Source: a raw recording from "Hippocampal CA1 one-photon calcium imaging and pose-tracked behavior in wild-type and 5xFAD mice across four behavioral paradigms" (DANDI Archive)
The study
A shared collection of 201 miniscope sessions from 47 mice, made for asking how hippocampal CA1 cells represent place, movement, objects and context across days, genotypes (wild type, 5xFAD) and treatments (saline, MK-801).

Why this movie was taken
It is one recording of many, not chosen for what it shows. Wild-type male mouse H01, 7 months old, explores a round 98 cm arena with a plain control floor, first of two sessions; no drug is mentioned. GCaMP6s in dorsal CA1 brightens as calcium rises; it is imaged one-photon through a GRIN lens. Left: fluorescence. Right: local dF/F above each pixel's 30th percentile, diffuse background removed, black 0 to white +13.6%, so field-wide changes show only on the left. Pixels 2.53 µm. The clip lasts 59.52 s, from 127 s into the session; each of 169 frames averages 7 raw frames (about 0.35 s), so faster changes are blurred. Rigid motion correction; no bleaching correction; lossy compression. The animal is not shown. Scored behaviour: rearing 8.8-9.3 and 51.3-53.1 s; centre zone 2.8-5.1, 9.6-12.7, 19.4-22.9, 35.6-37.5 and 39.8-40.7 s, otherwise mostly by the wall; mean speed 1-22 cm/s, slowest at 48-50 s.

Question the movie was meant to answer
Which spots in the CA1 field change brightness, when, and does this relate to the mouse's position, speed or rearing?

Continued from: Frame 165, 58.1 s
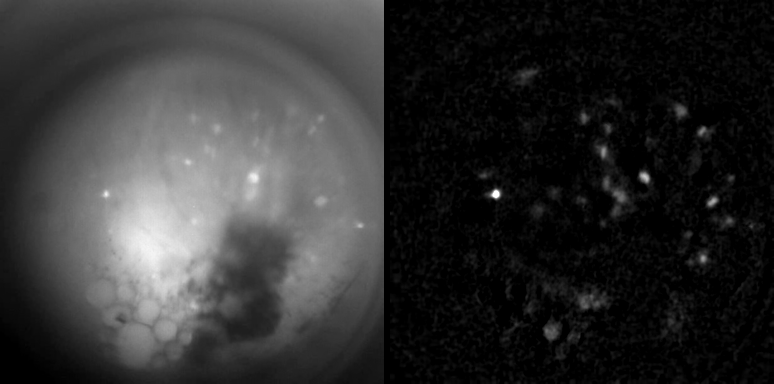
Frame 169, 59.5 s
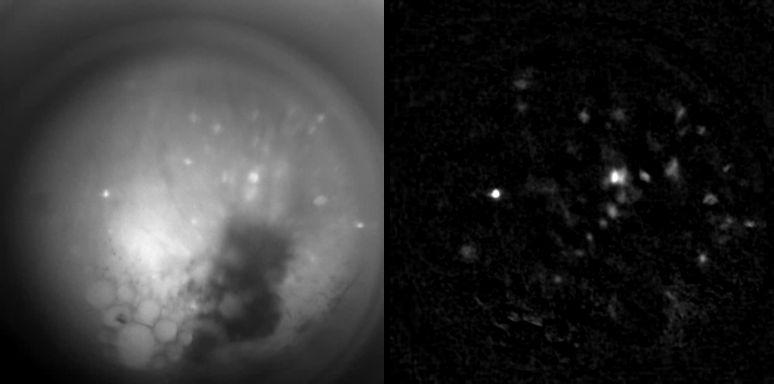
CA1 ends the clip as it began, handing firing between a few cells while the mouse stays outside the centre with no rear scored. Above the dark region, a cell barely visible at 58.1 s is strong by 58.8 s. The signal then broadens, and by 59.5 s its peak has shifted to the adjacent side and is far brighter, so a close or overlapping neighbour probably took over. The previously bright cell beside them dims stepwise as its calcium clears.

Closer to the haze, one cell peaks at 58.8 s and wanes as the cell just above it strengthens. The isolated far cell stays intense throughout, probably sustained by repeated spikes. A bubble-like body and a nearby patch fade by 59.2 s while these bursts continue, supporting separate origins.

Across this minute, the active subset turned over in both zones and during slow movement. Place, speed and rearing links remain unproven, because each condition recurred too rarely.

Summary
Dorsal CA1 works as a sparse network: each pyramidal cell fires in brief bursts, while inhibition normally keeps most of its neighbours quiet. GCaMP6s reports the calcium that enters with spikes and fades as it is cleared. From 0.0 to 59.5 s, small and changing sets of probable somata were active, with no sheet-wide burst visible at this time resolution. Many transients lasted one to three seconds, and close neighbours often took turns, as above the dark region at 5.3-7.4 s and 58.1-59.5 s.

Other cells stayed active longer. The lens-edge cell was bright from about 20 to 26 s, and again from about 36 to 46 s. The isolated far cell was active around all five centre visits, but also at 28.3-29.4 s and from 54.9 s to the end, away from the centre, and was silent from about 46 to 54.6 s. Local activity was lowest at 49-50 s, when the whole field under the lens also dimmed by about 5%; both recovered by 51.7 s. Motion or focus probably contributed to the diffuse patches and bubble-like signals.

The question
The movie answers this partly. It clearly shows which spots change and when: compare 0.0, 11.0, 22.0, 43.9 and 59.5 s. It does not establish a link to place. The isolated far cell is active in 66% of centre frames and 44% of the others, a difference chance could produce. It is bright at 11.0 s in the centre, weak at 22.0 s, also in the centre, and intense at 59.5 s outside, so it does not encode centre occupancy.

Speed is suggestive. Activity thins as the mouse slows from 15 to 1 cm/s between 44 and 50 s, but 6-8 s is busy at 3 cm/s, and 10-12 s, the fastest, is not unusually active. Across two-second bins, the rank correlation with speed is 0.42, within reach of chance. Another session of this mouse shows the same direction, and a session of another mouse the opposite. In other work, mobility-sensitive CA1 cells more often prefer high than low mobility [PMC9744181].

A dedicated rearing cell is not supported. The cell intense at 51.7-52.8 s, during the second rear, was as bright at 17.7-20.2 s without one and silent in the first rear. Exact position, heading, continuous speed and many more rears are needed.

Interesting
1. Burst duration differs between cells. The lens-edge and isolated far cells sustain calcium for seconds, whereas many neighbours fade sooner. This could reflect repeated spiking, different inputs, cell type or sensor level. I am confident of the difference, not its cause. Spike inference across the full session, with cell-type labelling, could test it.

2. The field-wide dimming at 49.6 s accompanies the slowest stretch while the image outside the lens stays steady. It could be quieter neuropil, changed blood volume or a focus shift. I am confident of the drop, not its cause. A calcium-independent reference channel could separate these.

3. Thin extensions brighten with bodies and fade sooner, at 29.8-30.5 s and 56.0-57.0 s, and one cell shows the same extension at 44.6 and 56.0 s. This could be dendritic invasion by strong bursts followed by faster calcium clearance. Confidence is moderate, because cells overlap and the extensions are faint. Two-photon imaging of sparsely labelled cells could trace the processes and time their signals.

